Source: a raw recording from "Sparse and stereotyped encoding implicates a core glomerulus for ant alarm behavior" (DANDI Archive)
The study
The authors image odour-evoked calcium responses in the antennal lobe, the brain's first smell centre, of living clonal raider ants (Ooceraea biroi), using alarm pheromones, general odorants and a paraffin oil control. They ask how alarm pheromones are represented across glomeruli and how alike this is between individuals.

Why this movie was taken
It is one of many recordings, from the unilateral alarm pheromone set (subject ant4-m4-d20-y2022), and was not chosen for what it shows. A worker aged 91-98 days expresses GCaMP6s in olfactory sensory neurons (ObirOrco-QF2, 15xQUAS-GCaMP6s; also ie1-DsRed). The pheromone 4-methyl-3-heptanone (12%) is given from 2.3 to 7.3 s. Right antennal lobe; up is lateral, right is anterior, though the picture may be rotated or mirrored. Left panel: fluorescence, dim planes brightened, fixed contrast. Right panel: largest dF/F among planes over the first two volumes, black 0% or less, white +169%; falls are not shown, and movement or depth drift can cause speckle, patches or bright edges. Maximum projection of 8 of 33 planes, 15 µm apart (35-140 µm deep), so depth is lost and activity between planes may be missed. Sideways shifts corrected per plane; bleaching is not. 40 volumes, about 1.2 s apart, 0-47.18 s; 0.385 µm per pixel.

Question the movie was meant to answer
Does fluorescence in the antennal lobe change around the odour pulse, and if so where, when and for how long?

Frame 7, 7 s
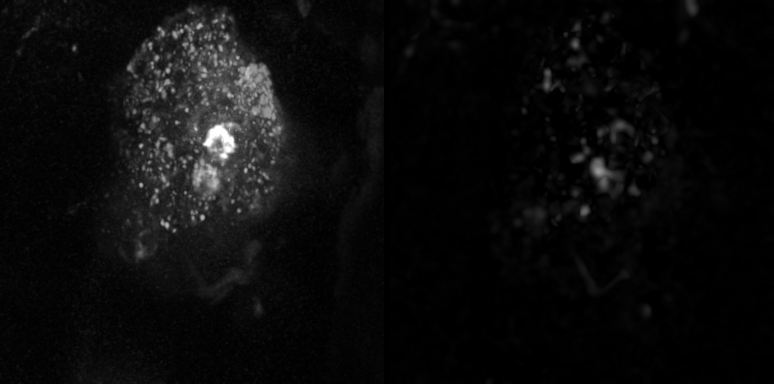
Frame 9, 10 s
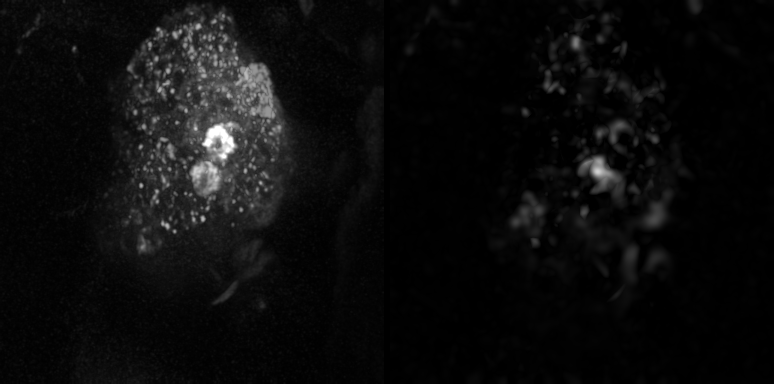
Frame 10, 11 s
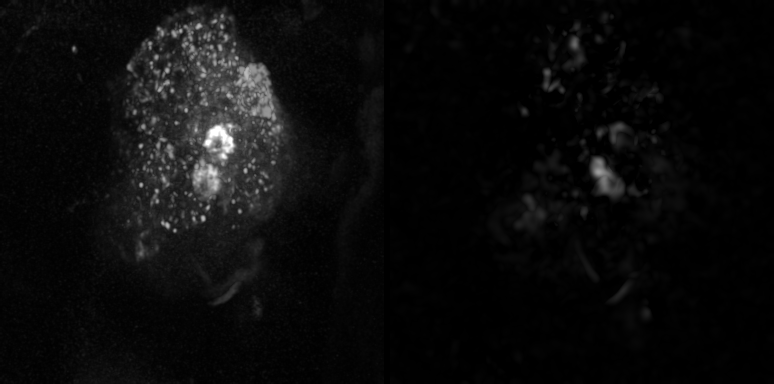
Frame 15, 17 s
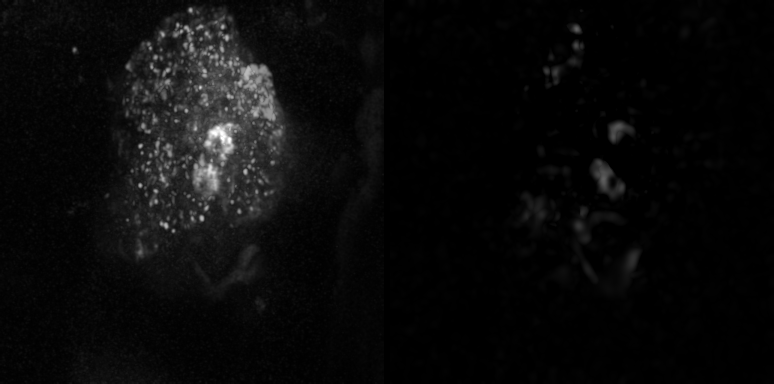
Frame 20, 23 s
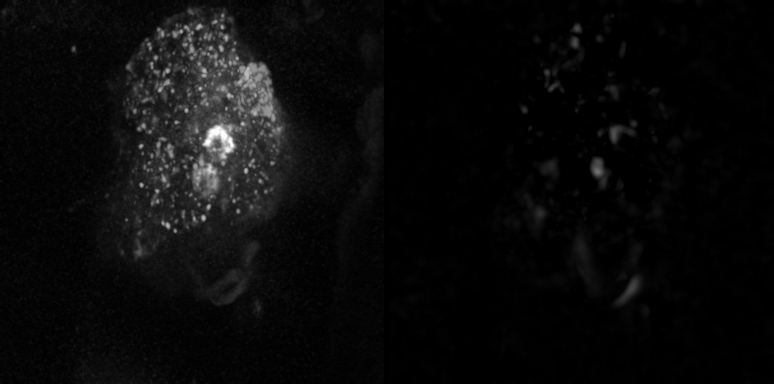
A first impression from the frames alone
The arc beside the ring may be a separate, dim glomerulus with a slower decay than the main responder. Seen: a faint cap is hard to see beside the ring at 0 to 5 s, appears in the fluorescence from 6 to 8 s, and stays in the same place through about 23 s. Its gain does not cover the ring. It holds at 17 to 22 s while the dimmer glomerulus declines, and it returns faintly at 29 s after the displacement. Inference: a third glomerulus with low resting fluorescence may lie against the ring, in the same or another plane, and its neurons may adapt or clear odour more slowly. Alternatively this is the edge of the ring's own response where the ring's core is too bright to show a gain, or ring fluorescence drifting outward with depth.

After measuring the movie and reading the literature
A dim odour-responding patch beside a bright glomerulus
In one ant, a small dim patch against a very bright smell-processing unit lights up in both trials with the stronger alarm odour, but whether it is a separate unit is untested and its slower fading did not repeat.

The tests that would decide this could not be run: there are no raw depth planes to show whether the arc is its own glomerulus, and no oil trial to show that the odour causes it. What follows rests on one ant.

The arc is real in the picture. Its outer cap, beyond the bright ring's rim and unsaturated, sat at 22.1 ± 2.2 display units in quiet frames and at 27.8 or more throughout frames 7-20. It appears at frame 6, drops at the displacement in frame 24 and returns faintly. Correcting by nearby tissue leaves that separation intact. In 2 of 2 trials at 12% it rises at the same ring-centred place and time. At 3% the rise panel resolves no arc, while cap fluorescence rises slightly, which is ambiguous.

Whether this is a separate glomerulus is inferred. In the main movie the limb keeps a 31-33% rise while the maximum-projected fluorescence falls back, pointing to a plane other than the brightest. Peak gain forms a nearly closed 8 by 14 um loop, but its dark centre lies on the ring's bright flank, where the baseline rule hides gain. The ring's own shoulder therefore remains a serious rival. So does drift: the ring brightens before odour, late displaced frames in the repeat reach response level in the cap, and the 3% movie makes a rim blob of its own.

Slower decay is not established. In the main movie, cap fluorescence does outlast the neighbour (+0.26, 0.11 to 0.39, tissue-corrected; half-time 30 against 22-24 s). The repeat does not show this (-0.07, -0.19 to 0.07). Cap dF/F gives +0.07 and -0.09. The limb outlasts the neighbour in both trials by dF/F (+0.39, +0.30), but it is read through the ring. So the clean part shows it in 1 of 2 trials by one readout. Neuronal adaptation or odour clearance was not tested.

The panels themselves could contribute: maximum projection merges planes, the left panel clips up to 60% of ring pixels, the right panel hides falls and damps gain beside bright pixels, and only two baseline volumes and 8 of 33 planes were used. They can create the arc shape and the apparent hold over the ring; clipping cannot create the unsaturated cap rise, although depth motion could.

The source paper was not available. The nearest paper opened, PMC11265976, reports medians of two to four glomeruli responding to this ketone and names six. Another weak responder is therefore ordinary; only its description here is new.

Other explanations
1. Out-of-plane flank of the ring glomerulus responding itself, visible only where baseline is dim (0.28). FOR: the arc hugs the rim, 56% of it lies on the bright ring and ring dF/F reaches 24% at frame 8. AGAINST: confined to one sector at this radius, extends beyond the rim. The deciding test, raw planes, cannot be run.
2. Depth drift exposing resting structure (0.19). FOR: the ring brightens at 1.2 s, before odour, and falls from 78 to 51. The arc collapses at pose jumps (frame 24; other6 frame 20). In other6, late displaced frames reproduce cap gain (53% at frame 31). The 3% movie makes a lasting blob on the ring's opposite rim. AGAINST: onset at frame 6 in both 12% trials, main-movie cap back at quiet level by 35 s, sideways shift under 0.5 px before frame 36, and separation from quiet survives tissue normalisation in the main movie.
3. Noise or display clipping (0.03). The cap is unsaturated and the rise repeats.

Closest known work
PMC11265976 (passages opened). SAME: clonal raider ants, GCaMP6s in OSNs, whole-lobe two-photon imaging, 4-methyl-3-heptanone for 5 s, sparse responses. Medians of 4 (young) and 2 (old) ROIs respond to it. It names PGb, PGa and G1-G4, and reports one slower decline, PGb to 3-hexanone in old ants. DIFFERS: ages, 3 and 48% doses, planes chosen per glomerulus. LEFT AS NEW: only the description of a dim patch against a bright ring in one ant, which cannot be assigned to a named glomerulus. PMC9941220 (same alarm pheromone, behaviour and chemistry; abstract opening only, not opened). Search 23 on decay gave mainly mouse work, not opened.

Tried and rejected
Needed but impossible: raw-plane depth and outline, detector saturation, oil control. Exponential fits were unbounded for the limb and for cap fluorescence, loose for cap dF/F (28.6 ± 17 s against 19.3 ± 6.5 and 14.8 ± 3.3). Cap fluorescence half-time was 30.2 s against 24.2 and 21.8 s, which goes against my reading; dF/F half-times were 23.0 against 24.2 and 23.0 s. Automatic arc masks were contaminated in other6 and other4, so fixed ring-centred regions were used. Limb fluorescence normalisation failed because its rise is near zero. The 3% trial was not accepted as a dose test.

